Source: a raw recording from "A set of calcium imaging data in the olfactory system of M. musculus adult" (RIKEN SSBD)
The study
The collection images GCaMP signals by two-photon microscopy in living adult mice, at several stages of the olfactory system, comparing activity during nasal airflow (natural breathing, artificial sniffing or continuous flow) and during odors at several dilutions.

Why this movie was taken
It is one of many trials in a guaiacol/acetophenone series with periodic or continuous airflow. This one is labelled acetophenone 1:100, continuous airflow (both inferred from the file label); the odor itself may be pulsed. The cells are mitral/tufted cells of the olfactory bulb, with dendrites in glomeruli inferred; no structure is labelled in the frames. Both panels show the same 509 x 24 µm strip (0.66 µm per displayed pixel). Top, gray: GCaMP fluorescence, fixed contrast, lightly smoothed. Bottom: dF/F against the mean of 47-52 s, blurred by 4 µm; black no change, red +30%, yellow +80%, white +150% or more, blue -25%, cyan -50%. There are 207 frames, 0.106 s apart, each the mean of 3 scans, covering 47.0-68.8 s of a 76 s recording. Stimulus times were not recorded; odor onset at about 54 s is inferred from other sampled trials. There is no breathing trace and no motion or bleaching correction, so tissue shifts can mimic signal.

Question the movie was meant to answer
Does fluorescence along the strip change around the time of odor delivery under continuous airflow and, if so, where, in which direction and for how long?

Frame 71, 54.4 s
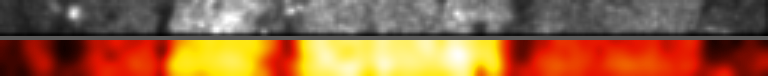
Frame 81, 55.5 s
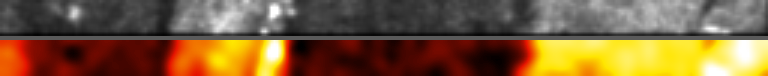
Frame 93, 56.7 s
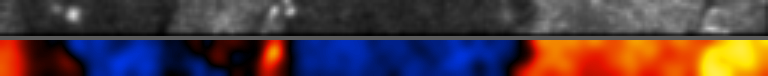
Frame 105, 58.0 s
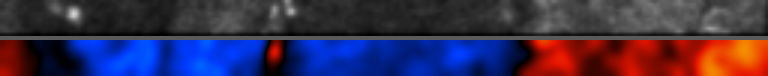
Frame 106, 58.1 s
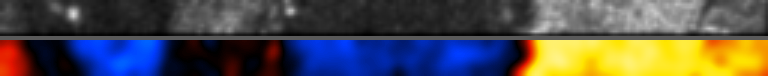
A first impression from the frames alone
One territory answers only the start of the odor, then ignores every later pulse. The early territory is among the first and strongest responders (about +130%), yet fades within about 1 s and sits at -15 to -20% with no visible modulation while neighbours keep pulsing to about 60 s. The patch differs: it still pulses while below baseline. The early territory therefore lacks both phasic and tonic signal. Candidates are rapid sensory adaptation or depolarization block in high-affinity axons, strong presynaptic inhibition, or shunting of the tufts. The summary reports that guaiacol makes the same territory pulse throughout, so the shutdown would be odor-specific rather than a fixed property of the glomerulus.

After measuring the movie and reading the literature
One odor silences a glomerulus, outlasting the odor
In three of three acetophenone trials in one imaged strip of mouse olfactory bulb, one territory responded for about half a second and then went silent, and in the single trial with rhythmic airflow its airflow rhythm also vanished and had not returned about 8 seconds after the odor responses ended.

The cause is untested: these movies carry no axon or glutamate signal and no dose series. What can be settled is what the territory does.

In 3 of 3 acetophenone trials (42, 41, 44), one mitral/tufted territory about 122 µm wide responds for one or two pulses, then goes silent below baseline. In 0 of 3 guaiacol trials does it stop during the odor. The strip is the same throughout, presumably one mouse. Averaged over the cycle, at most 0.042 of baseline is left, against about 1.5-1.7 in the broad territory. That residue is above error, but a dark gap and a bright spot carry more, so scattered light is the likely source. The same measure finds 1.5 in this territory under guaiacol.

The most interesting part rests on one trial. Under periodic airflow (44) the territory follows each airflow pulse at 0.443 of baseline before odor. It falls to 0.008 during odor and 0.0005 from 61 to 68.8 s. The other 5 of 6 territories are rhythmic by the end, so airflow did not stop. Two of them, left and patch, are suppressed and then recover, the patch to nine times its earlier rhythm. Guaiacol under periodic airflow gives only a pause of about 1.5 s (1 of 1).

I tested whether the first responder is the one that shuts off. In 2 of 2 continuous acetophenone trials it rises first of 6 at 4 of 4 thresholds, and latency tracks loss (rho 0.89, n = 6, same territories). Several results go against a rule. Its lead is under one frame. It also leads the clear responders under guaiacol, yet keeps pulsing. In 44 all six cross threshold in one frame, and its response is below its own airflow pulse. Peak size does not predict loss (rho -0.31). My earlier block-level gradient and its reversal under guaiacol did not survive.

Could the processing make this? Each frame averages 3 scans (0.106 s), which would hide faster modulation but not 0.6 s pulses, which are plain in neighbors. Offset and the chosen baseline change the percentages: in 44 the large drop is partly because the baseline includes airflow pulses. The clip stops at 68.8 s of 76 s, so 'no return' means within the clip. Only a flattened projection is seen.

Loss of receptor-neuron drive is the best reading (about 50%), with bulbar inhibition close (about 40%). 'Odor-specific' is not established because dose differs tenfold. Nearest known work is PMC8059884: fast dose-dependent adaptation of glutamate input. What is left as new is the lasting loss of airflow drive, in one trial. The source paper could not be read and may plot these trials.

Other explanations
1. Inhibition inside the bulb, including long-lasting inhibition or lingering odor effects: about 40%. For: PMC11908152 models interglomerular inhibition acting most on high-affinity glomeruli; PMC8474650 finds output adapting more than input; PMC8578712 finds mitral/tufted suppression persisting under GABA-B block. Two more territories in 44 (left, patch) lose the airflow rhythm and recover, patch to 9 times its earlier size, a rebound that inhibition could also give. Against: silence outlasts neighbors' odor pulses by about 8 s.
2. Block or shunt of mitral/tufted tufts: about 5%; block should hold calcium up.
3. Artefact: under 3%. Repeats in 3 of 3, is bounded to the territory, and activity is present again in every later trial opened.
4. Odor identity or dose: cannot be separated (acetophenone 1:100, guaiacol 1:1000). The reader's 'odor-specific' is not established.

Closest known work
PMC8059884 (opened), nearest: glutamate input to mitral/tufted dendrites goes from steady inhalation-driven transients at low dose to highly adapting ones at higher dose, and below-baseline suppression often comes with reduced glutamate. Same: fast loss of pulses, suppression. Left as new: one territory's airflow rhythm lost with the odor response and not back about 8 s later, in one trial.
PMC11908152 (opened): most sensitive mitral/tufted glomeruli are most non-monotonic with dose; states this is not rapid adaptation, unlike here.
PMC4585128 (opened): minutes-long partial habituation after 30 s of odor, assigned to receptor neurons.
PMC8474650 (opened): output adapts more than input; supports the rival.
PMC8578712 (opened): postsynaptic blockade reduces adaptation; partly supports the rival.
PMC5890244 (opened): strong ligand gives an early stereotyped burst.
PMC4672005 (opened): abrupt change after the first sniff.
PMC7335155 (not opened; listed): antagonism in receptor neurons.

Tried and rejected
Hidden normal-size pulse: rejected (at most 0.042 F0). Bleaching, focus, motion: rejected. Fixed property of the territory: rejected by 3 guaiacol trials. 'One pulse only': narrowed to 1-2, trial 42 has a second shoulder. Unique shutdown: rejected, the left territory retains less or the same by 57.5 s (0.09-0.10 vs 0.04) and the patch declines slowly.
Withdrawn from my draft after a check: (a) the latency-retention correlation for 44 (0.72), contaminated by airflow pulses in the window; (b) its 'reversal' under guaiacol, driven by territories that barely respond; (c) block-level p values and 'gradient' as evidence: within territories the correlation is inconsistent (-0.98 to 0.9), and leaving out the early territory lowers it from 0.84-0.85 to 0.58-0.60. What stays is rho 0.89 over 6 territories in each of 2 continuous trials, the same 6 territories. (d) 'Strongly activated': peak size does not single it out.

